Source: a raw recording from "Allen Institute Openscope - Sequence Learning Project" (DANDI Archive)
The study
Head-fixed mice on a running wheel passively watch three 2 s natural movie clips (A, B, C) while two-photon imaging covers four visual cortical areas at two depths each. Random-order sessions precede and follow training on the fixed sequence A-B-C. The project asks whether cortical neurons come to predict a learned sequence, and whether this is common to several areas.

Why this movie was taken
It is one excerpt of many, not chosen for its content; a random-order session after three recorded training sessions, 66 min in. Awake male mouse 686381 (Cux2-CreERT2;Camk2a-tTA;Ai93), primary visual cortex, 275 µm deep. GCaMP6f in upper-layer excitatory neurons brightens when a cell fires. Left: fluorescence. Right: dF/F against each pixel's clip median, black 0% to white +51%, so decreases are not shown. Speckle is noise. Four raw frames averaged, about 0.42 s per frame, 59.33 s; 1.21 µm per pixel; smoothed, motion-corrected. Onsets (s), 2 s each: grey until 6.8; C 6.8, 20.8, 30.8, 34.8, 36.8, 44.8, 50.8, 52.8, 58.8; A 8.8, 12.8, 16.8, 18.8, 22.8, 26.8, 38.8, 40.8, 54.8; B 14.8, 42.8, 46.8, 56.8; grey 10.8, 24.8, 28.8, 32.8, 48.8. Mean running speed 0 cm/s throughout.

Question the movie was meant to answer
Which cells, if any, change in brightness, when, and does this relate to particular clips or the grey screen?

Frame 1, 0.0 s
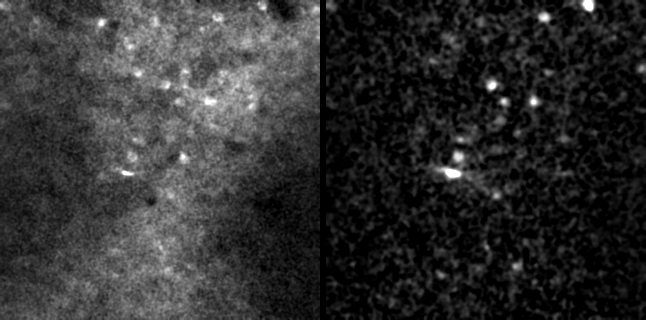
A small, scattered group of excitatory neurons in primary visual cortex is active while the mouse sits still before a grey screen, 6.8 s before the first clip. At 275 µm, these Cux2-lineage cells probably lie in deep layer 2/3 or near layer 4. They receive thalamic and local cortical input, local inhibition, and feedback from higher visual areas, and they usually fire sparsely. Spiking admits calcium through voltage-gated channels, and GCaMP6f brightens within tens to hundreds of milliseconds, then fades over roughly a second, so each flash reports recent firing.

About ten compact spots stand above their clip medians, mostly soma-like, among a dim neuropil of fine processes. The strongest, left of centre, is elongated with a faint tail, so it may be a soma caught with part of a dendrite. Small dark gaps are probably blood vessels, and the broad dim zones may be shadows of vessels above. Some cells bright in raw fluorescence show little dF/F, suggesting high resting signal rather than extra firing.

With no clip yet shown in this excerpt, this activity could be spontaneous, related to internal state, or carried over from earlier stimulation. The test is whether particular cells follow A, B, C or grey repeatedly, now that trained order is broken.

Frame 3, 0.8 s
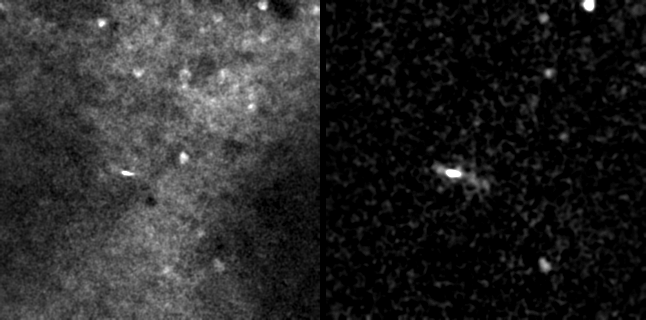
With the screen still grey, activity moves from one sparse set of neurons to another, and shared activity in the surrounding neuropil probably falls. Three somata in the upper centre and the round one beside the elongated cell were bright at the start. They dim within 0.4 s and are nearly gone by 0.8 s, which fits calcium clearance and GCaMP6f decay after a short burst.

Meanwhile a soma in the lower right switches on by 0.4 s and stays lit, and another in the upper right peaks then and dims. The elongated cell and the one at the top right edge stay saturated, so they have probably kept firing, although display clipping could hide a slow decay. Faint signal now flanks the elongated cell on both sides, which strengthens the idea of dendrites in the plane.

The diffuse background weakens by about 3% while the fine structure of the tissue stays sharp, which suggests less input from local and distant axons. With no stimulus change or running, this turnover looks spontaneous.

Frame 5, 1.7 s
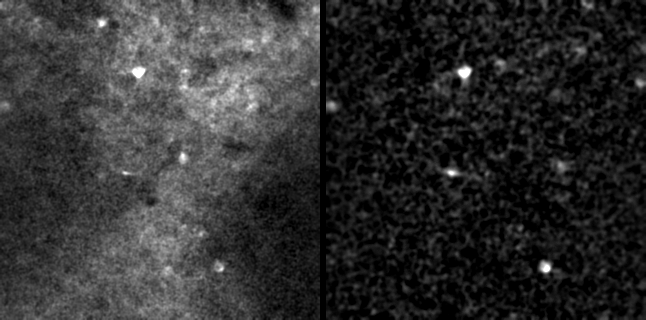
Activity passes to yet another few neurons while the screen is still grey, and the earlier ones shut down. A soma in the upper left, dimly visible until now, goes from baseline to saturated dF/F between 1.3 and 1.7 s. A jump that fast and large probably reports a burst of several spikes, with calcium entering faster than it is cleared. A cell at the left edge lights by 1.3 s and is already fading, while the lower-right soma strengthens and stays bright, so it has probably fired again.

The top-right cell is almost dark by 1.7 s and the elongated cell has shrunk to a weak core, so their earlier saturation may have partly hidden decay rather than shown continued firing. The elongated cell's flanking signal fades with it, consistent with processes of the same neuron.

Diffuse neuropil signal rises slightly at 1.7 s, perhaps from renewed shared input, though it is close to the noise.

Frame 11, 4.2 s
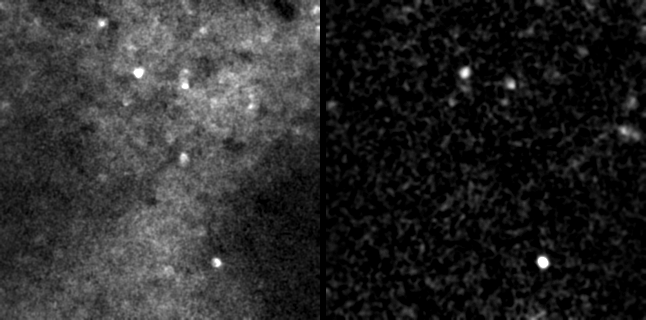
Neurons keep taking turns under the grey screen, and their calcium signals now differ clearly in duration. The upper-left soma peaks near 2.1 s, when faint processes beside it, probably its dendrites, also light up. Its signal then shrinks steadily but is still present at 4.2 s. This is slower than GCaMP6f decay after a single spike, so a large calcium load or continued firing is likely.

By contrast, the soma just to its right and one right of centre flash at 2.1 s and are nearly gone by 2.5 s, suggesting only brief firing. Several upper-right cells light between 2.1 and 2.5 s and fade by 4.2 s, while an upper-central pair peaks together at 3.8 s, perhaps through shared input.

The lower-right soma had largely faded by 2.1 s; the spot saturated from 3.4 s lies about 6 µm away and is probably an adjacent neuron, not renewed firing of the first.

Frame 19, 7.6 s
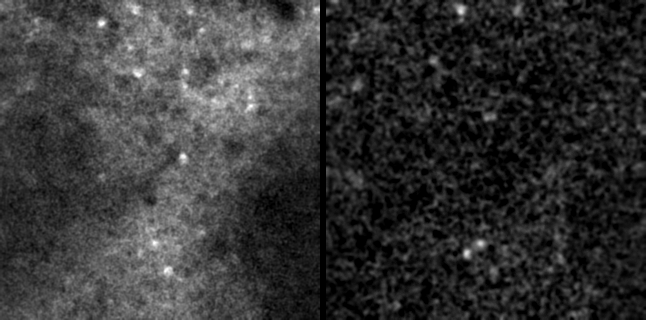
The network goes from spontaneous turn-taking into the first clip, C (onset 6.8 s), and nearly every active soma falls quiet before a weak, broader signal appears. Under grey, the upper-left and lower-right somata continue to fade and are nearly gone by 5.5 s, when a cell near the top left corner saturates. It stays bright until 6.3 s, as an upper right-of-centre cell peaks. By 6.7 s both are only faint and by 7.2 s at baseline, so their firing had probably stopped and calcium cleared within about a second.

The lull, and a dip in diffuse signal, are already present at 6.7 s, around C's onset, so C may have had no part in starting them; a chance gap in spontaneous firing is likely. At 7.6 s diffuse neuropil signal rises about 6% across much of the field, and a few somata brighten modestly, including a neighbouring pair in the lower centre. This probably reports visually driven axonal and dendritic calcium with sparse spiking. Its delay could reflect clip content rather than onset; later C presentations must test this.

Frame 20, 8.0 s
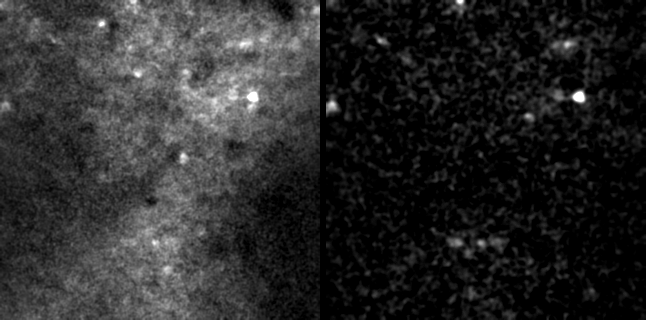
About 1.2 s into the first C, activity concentrates in a few neurons while the shared neuropil signal falls back. A soma in the upper right goes from baseline to saturated dF/F within 0.4 s and stands out in raw fluorescence too, so it probably fired a burst of several spikes. It lies just beside a cell that was already visible at rest, and that neighbour does not brighten with it. The weaker patch on its other side could be its dendrite or another cell.

Cells at the left and top edges and a small group farther up on the right also light, less strongly. In the lower centre, one of the paired somata fades while the other persists, so their shared onset does not mean matched firing.

The neuropil rise at 7.6 s was brief, which weakens its reading as a sustained visual drive. The burst could be tuned to content at this point in C, but similar jumps occurred under grey, so only repetition would show it.

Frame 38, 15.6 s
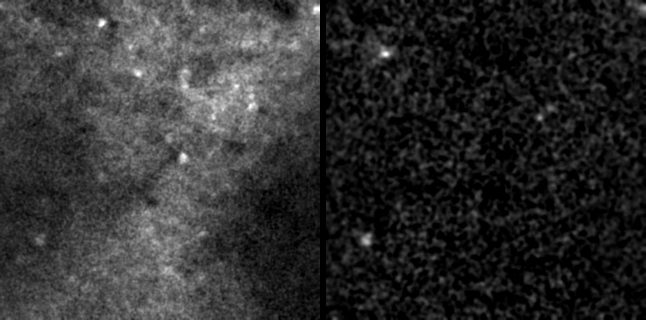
Single clips recruit only a few neurons at a time, and one soma now offers the first hint of a repeatable response, while the shared neuropil signal begins to follow the screen. The upper-right cell that burst during C is close to baseline by 9.3 s. An adjacent soma saturates at 8.8 s as C gives way to A, fades through A, and bursts again in grey at 11.8 s, staying bright until 12.6 s. Offset-related or spontaneous firing could explain it. The resting-bright neighbour brightens at 12.6 s, still under grey, and fades slowly.

A soma near the right edge lights weakly 1.7 s into the first A (10.5 s) and more strongly 1.5 s into the second (14.3 s). It may be driven by late content in A, but two trials could match by chance. A lower-left soma lights at 14.7 s, as A ends, and still glows at 15.6 s beside a newly lit upper-left soma, so its firing did not start with B.

Diffuse signal falls 1 to 4% within a second of each A, recovers in the grey between, and rises about 5% by 0.8 s into B, so shared input probably changes with the clip.

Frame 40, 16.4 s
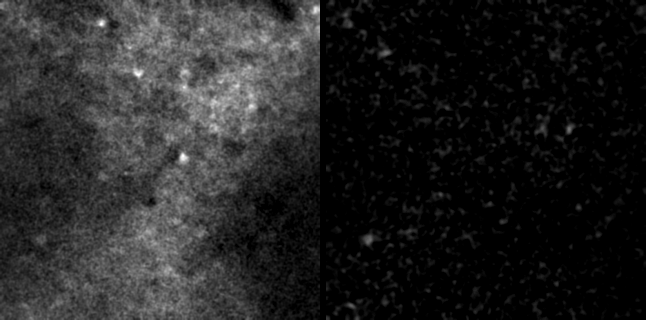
Late in the first B, the few active neurons fall quiet and shared signal drops across the whole field. The upper-left soma, strongly lit at 15.6 s, weakens steadily to a faint remnant by 16.4 s, as expected if firing stopped and calcium is being cleared. The lower-left soma fell mostly by 16.0 s and then held at a low level, so a little further firing is possible. At 16.0 s a soma near the top left corner and another in the lower centre brighten modestly, but both are nearly gone 0.4 s later, which suggests only a few spikes each.

The field-wide drop of about 5% at 16.4 s, 1.6 s into B, probably means less synaptic drive to neuropil, perhaps through inhibition. Resting-bright cells keep their contrast against the neuropil and the tissue's fine structure is unchanged, so a shift in focus is unlikely and the somatic decay is probably real. With one B presentation, none of these cells can yet be called B-responsive.

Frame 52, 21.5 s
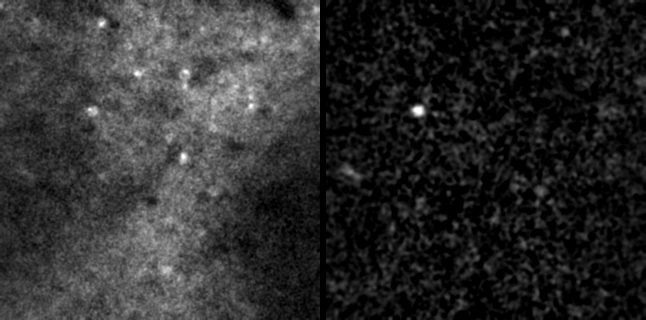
Through two back-to-back A clips (16.8 and 18.8 s), neurons fall almost silent and then a few fire near the end of each, giving the first real sign of a repeated clip response. As B gives way to A, the upper-left soma that burst under grey at 1.7 s saturates at 16.8 s. It has faded to a remnant by 17.3 s, so A's content did not start it.

The right-edge soma lights again at 18.5 and 20.6 s, 1.7 to 1.8 s into each A, as it did late in both earlier As. Late content in A probably drives it. At 18.5 s the top-right-corner cell that also lit at 14.3 s joins in, and a second upper-left soma, active as the previous A ended, peaks at 18.9 s as the next A begins. In the second A a soma near the top left corner saturates. Between these bursts diffuse signal stays low.

At 21.5 s, 0.7 s into C, a different upper-left soma bursts while diffuse signal stands about 6% above its late-A level. The rise began within 0.3 s of C's onset and resembles that in the first C, so visually driven input is likely.

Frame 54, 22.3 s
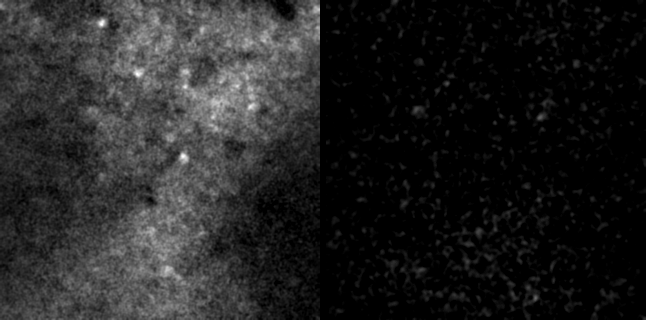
Early in the second C, firing passes from the upper-left soma to one in the upper right, but not to the neuron that burst at this point in the first C. The upper-left signal falls clearly by 21.9 s and is nearly gone by 22.3 s, so its burst was probably brief. At 21.9 s, 1.1 s into C, the upper-right soma goes from baseline to strong dF/F and stands out in raw fluorescence. The first C also evoked an upper-right burst at about 1.2 s, but that cell lies about 50 µm away and stays dark now. The present soma was also weakly active in grey at 11.4 s and in B near 16.0 s, so neither cell shows a repeatable C response.

At 22.3 s the new signal collapses to a faint remnant as diffuse signal falls about 4% over most of the field, least in the lower part. A similar fall came 1.2 to 1.6 s into the first C. Resting-bright cells keep their contrast, so a shift in focus is unlikely; weaker drive or inhibition, with calcium clearance, explains the drop better.

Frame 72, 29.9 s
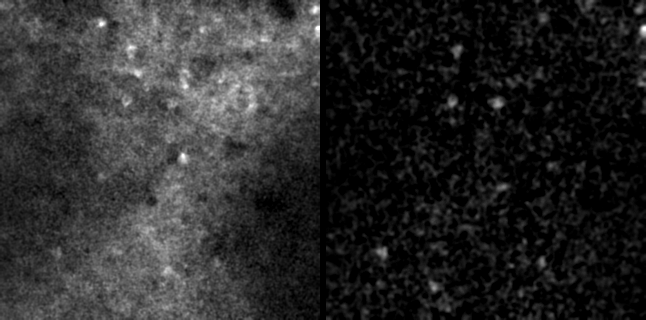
Across two cycles of A then grey, the neuropil and the number of active neurons both follow the screen. Diffuse signal drops 3 to 4% within a second of each A and rises by a similar amount in each grey. In the middle of A almost no cell is active, against four to six in the middle of grey. A could engage inhibition or withdraw drive, with spontaneous firing returning under grey; the tissue stays in focus throughout.

The lower-left soma that lit as an earlier A ended lights again at 24.8 s, as this A ends, so late content or offset may drive it. A different lower-left neuron and an upper-central one then saturate in grey at 25.2 to 25.7 s and decay by 26.5 s. At 28.6 s, 1.8 s into the next A, a lower-right soma saturates, while the right-edge and top-left late-A cells light only weakly, and at 24.4 s neither was clear. Their response therefore varies from trial to trial.

At 29.9 s in grey several somata are lit again. The saturated one at the top right edge lies over 60 µm from the cell active at the start, so it is another neuron.

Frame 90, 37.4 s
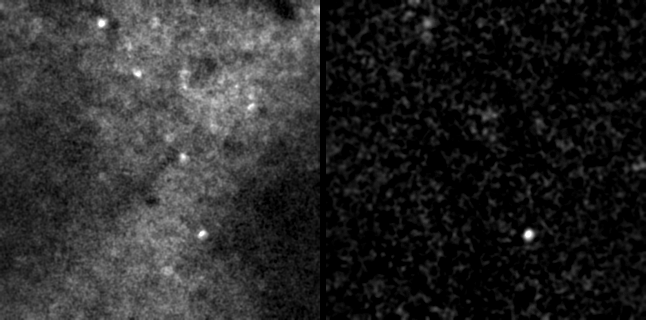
One of the strongest bursts comes from a resting-bright neuron near the top left, and calcium fills its dendrites as well as its soma. The soma is already lit at 34.5 s, late in grey, and saturates at 34.9 s, when a thin process lights for about 100 µm and a fainter branch descends, probably because backpropagating spikes, perhaps with dendritic events, opened calcium channels along them. C began at 34.8 s, so it cannot have started this firing, though it may have added to it. By 36.2 s the dendrites are dark but the soma still glows, and it is faint by 37.4 s.

The upper-left soma active at 29.9 s saturates in grey at 30.7 s, dims, and bursts again 1.6 s into C (32.4 s), then fades in the next grey as a lower-right soma lights. A lower-centre soma, weak 1.4 s into one C, saturates 1.8 s into it (36.6 s) and is already decaying 0.6 s into the next.

Diffuse signal rises 2 to 4% within 0.7 s of each of the three C onsets and falls back by about 1.5 s, as in both earlier Cs, so a brief C-onset response now looks repeatable.

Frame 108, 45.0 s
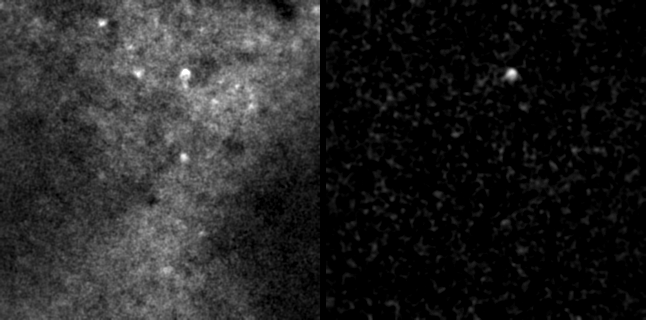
Late A again recruits the same few neurons, and the neuropil stays low through A and rises in B. The lower-centre soma that burst late in C still glows at 38.7 s, as that clip's successor ends, and is dark by 40.0 s. Few cells are active midway through either A. At 40.4 s, 1.6 s into the first, a right-side soma saturates while the right-edge and top-left late-A cells light. At 42.5 s, 1.7 s into the second, that pair lights again with the top-right-corner cell. The right-edge cell has now lit late in seven of eight As, once weakly, so late content in A probably drives it. It is not exclusive: it also lights at 38.7 s as C ends and at 43.3 s in B, and the corner cell has fired in grey.

Diffuse signal rises about 6% by 0.5 s into B and is back down by 1.8 s. As it falls, the resting-bright upper-central neuron lights (44.6 s) and is still strongly lit 0.2 s into C, so its firing began late in B. An upper-left soma lights in B as a ring, as expected when GCaMP6f is excluded from the nucleus.

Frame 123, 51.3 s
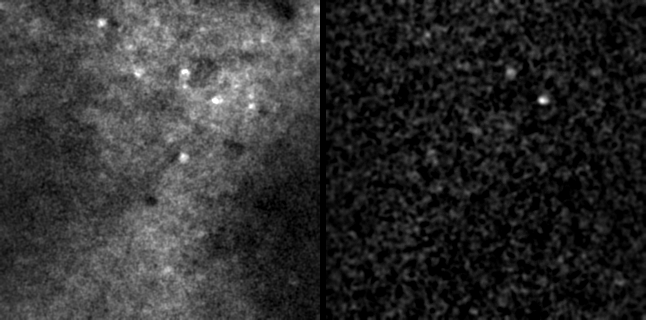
Firing almost stops late in C and early in B, then the resting-bright upper-central neuron repeats its late-B burst. Dark by 46.3 s, it saturates at 48.4 s, 1.6 s into B, stays saturated as grey begins and fades by 49.7 s. It fired 1.8 s into the previous B too, so late-B content may drive it. It stayed dark late in the first B, however, and it saturates again 1.3 to 1.7 s into this grey, so B is not required. A small lower-centre soma that lit late in the previous B also lights weakly at 48.4 s.

An upper-right soma, weak 1.2 s into B, lights again in that grey and is dark by 51.3 s. A neighbour just below it, weakly lit in late grey, saturates from 50.9 s, only 0.1 s into C, as the upper-central signal fades. C may add to its drive, but spontaneous firing explains its start.

Diffuse signal rises about 5% by 0.8 s into B, as in both earlier Bs, so this response repeats. It is already raised in late grey before this C, but climbs about 2% further by 0.5 s into the clip.

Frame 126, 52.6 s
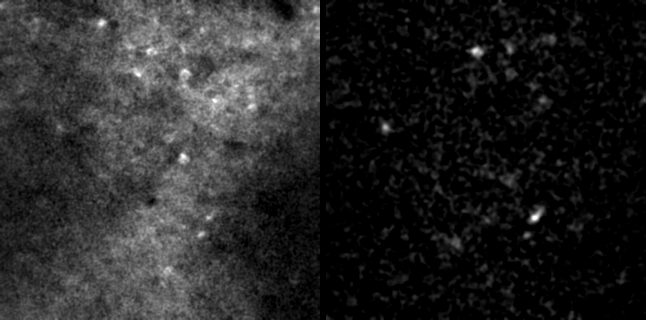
About halfway through this C, firing moves to new neurons, and no single upper-right cell repeats its C response. Three Cs have now shown upper-right activity about 1 s in, but in three different neurons some 20 to 55 µm apart. The one lit this time began in grey and fades steadily, as expected when firing stops and calcium clears, so C does not sustain its activity.

A soma left of centre bursts at 51.8 s, then collapses to a faint remnant by 52.2 s. Diffuse signal falls nearly 3% with it, as it did 1.2 to 1.6 s into the first two Cs. Resting-bright cells keep their contrast, so weaker drive or clip-locked inhibition is more likely than focal movement.

At 52.6 s, 1.8 s into C, somata in the upper centre, at the left and in the lower right are lit. The upper-centre and left somata also lit together at 38.7 s, as an earlier C ended, and the upper-centre one lit as the first C ended (8.8 s). They may therefore respond to late content in C. The lower-right signal began weakly at 52.2 s and is now elongated, probably including a proximal dendrite.

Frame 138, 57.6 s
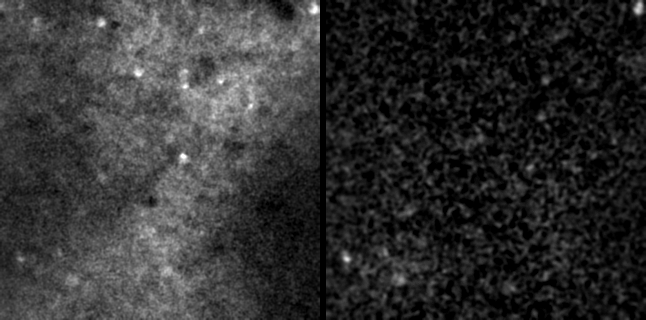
Firing thins out through the second C and most of A, returns late in A, and gives way to a broad neuropil rise in B. The late-C group returns only in part: its upper-centre soma lights weakly at 54.7 s, 1.9 s into C, while the left and lower-right ones stay dark. A lower-edge soma lights at 54.3 s, 1.5 s into C, as it did 1.2 s into an earlier C (32.0 s), and is dark by 55.1 s.

A is almost silent at 0.3 and 1.2 s. At 56.4 s, 1.6 s into it, a lower-right soma and one left of centre burst, and the lower-right neuron that fired late in A at 28.6 s lights weakly. At 56.8 s the upper-left soma that lit at two earlier A endings bursts again. Late A thus recruits some familiar cells, although the right-edge one stays dark. The upper-left and left-of-centre cells are gone by 57.6 s, when the top-right-corner cell lights.

At 0.8 s into B, diffuse signal stands about 7% above its level at onset while resting-bright cells stay sharp. All four Bs have now shown such a rise, which favours visually driven neuropil calcium. The rises in C are earlier, briefer and usually smaller.

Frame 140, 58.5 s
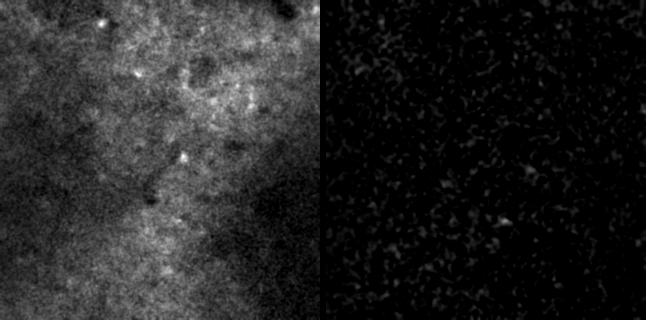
Late in B, the few active neurons fall quiet and the neuropil rise from mid-clip collapses. The lower-left soma and the top-right-corner cell lose nearly all their dF/F by 58.1 s, consistent with brief firing followed by calcium clearance. The soma just to the right of the lower-left one still glows then and is gone by 58.5 s, so its firing probably lasted slightly longer. A small lower-centre soma, faint at 58.1 s, strengthens slightly by 58.5 s. The same cell lit late in the two previous Bs and perhaps faintly in the first, so it may respond weakly to late content in B.

Diffuse signal falls modestly at first, then by nearly 5% at 58.5 s, 1.7 s into B. It also fell late in the earlier Bs, less far by the last sample in the third. Falling drive or inhibition tied to late content is therefore likely. The resting-bright cells keep their contrast against the neuropil, and the fine structure of the tissue does not change as it would if the plane had shifted, so focus is unlikely to explain the drop.

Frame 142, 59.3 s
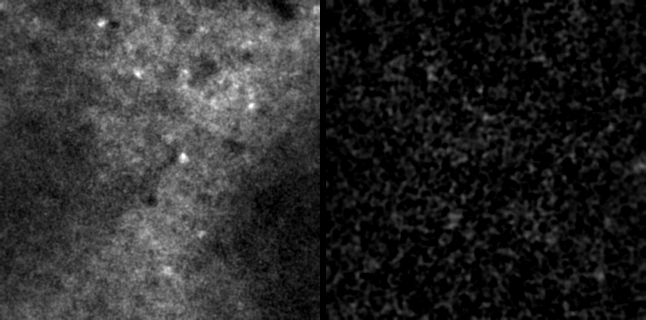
The sampled neurons are almost silent as B gives way to the last C, with no strong somatic burst in C's first half second. Three or four weak spots left and right of centre appear at 58.9 s, about 0.1 s into C, and are gone by 59.3 s. They are too early to credit to C's content and barely exceed the noise. The lower-centre spot seen at 58.5 s is dark by 58.9 s, so sustained firing there is unlikely.

Diffuse signal recovers by about 3% within 0.4 s and holds until the end, matching the early rise after other C onsets. With the tissue still in focus, new visual input is the likeliest cause. The recording ends before C's usual fall after 1 s.

Across the minute, the neuropil follows the clips: it falls in A, rises in mid-B and rises briefly after C begins. Somatic firing is sparse throughout and densest under grey, but late A repeatedly recruits a small, variable group of neurons, with weaker candidates late in B and in C.

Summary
In this still, awake mouse, upper-layer excitatory neurons in primary visual cortex fired sparsely, with a few somata active at a time and different cells taking turns. Spikes admit calcium, GCaMP6f brightens, and the signal fades within about a second unless firing continues. Activity was densest under grey: about four cells were active in mid-grey after 6.8 s, against one in mid-A. In this mouse line many single spikes escape detection [PMC8060029], so silence here means little firing, not none.

The neuropil, which pools calcium from many fine processes, followed the screen. It fell in A, rose about 3 to 6% in mid-B and dropped again by the end, and rose briefly after C began. A neuron near the top left filled its dendrites with calcium at 34.9 s. The tissue stayed in focus during the main falls (16.4, 22.3, 58.5 s), so these are not focal artefacts.

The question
Yes, partly. The clearest relation is in the neuropil: clip and time within it explain about two thirds of the change in field brightness, far more than shuffled labels do. All four Bs show the mid-clip rise. In other V1 imaging, neuropil responses were likewise more reliable than somatic ones [PMC5519560].

Among somata, late A repeats best. A right-edge cell lit 1.5 to 1.8 s into seven of nine As (10.5, 14.3, 18.5, 20.6, 28.6 weakly, 40.4, 42.5 s), and a top-left cell in five, two or three of them weakly. The pattern of active cells late in A and late in B was more alike across repeats than with shuffled labels. Weaker candidates are a lower-centre cell late in B (44.2, 48.4, 58.5 s) and an upper-centre cell at C's end (8.8, 38.7, 52.6, faintly 54.7 s). The upper-right bursts in C (8.0, 21.9 s) came from different neurons. Many bursts came in grey or matched no clip. One minute cannot test learned prediction.

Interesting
The burst at 34.9 s lit a process about 100 µm long and a branch, which had darkened by 36.2 s while the soma still glowed. The soma was already lit in late grey at 34.5 s. Backpropagating spikes could explain this, with faster calcium clearance in thin dendrites. I am fairly confident of the dendritic signal, but not of its cause. Faster imaging with somatic recording, or local sodium-channel block, would test it.

A stays nearly silent until its last half second, when a few cells fire. Its early content may suppress this patch and its late content excite it, or cells may anticipate the next change. Confidence in the repeat is moderate, in the cause low. Aligning many As, followed by different stimuli, would separate the two.

The neuropil's A dip and mid-B rise also appear in recordings from another depth in this mouse and from another mouse's higher visual area, but not in one from a mouse that ran for most of the recording. The change scales mostly with local fluorescence, as indicator signal should; a small contribution of screen light is not excluded. A calcium-insensitive reference dye and axon-targeted GCaMP in thalamic or feedback inputs would test its source.

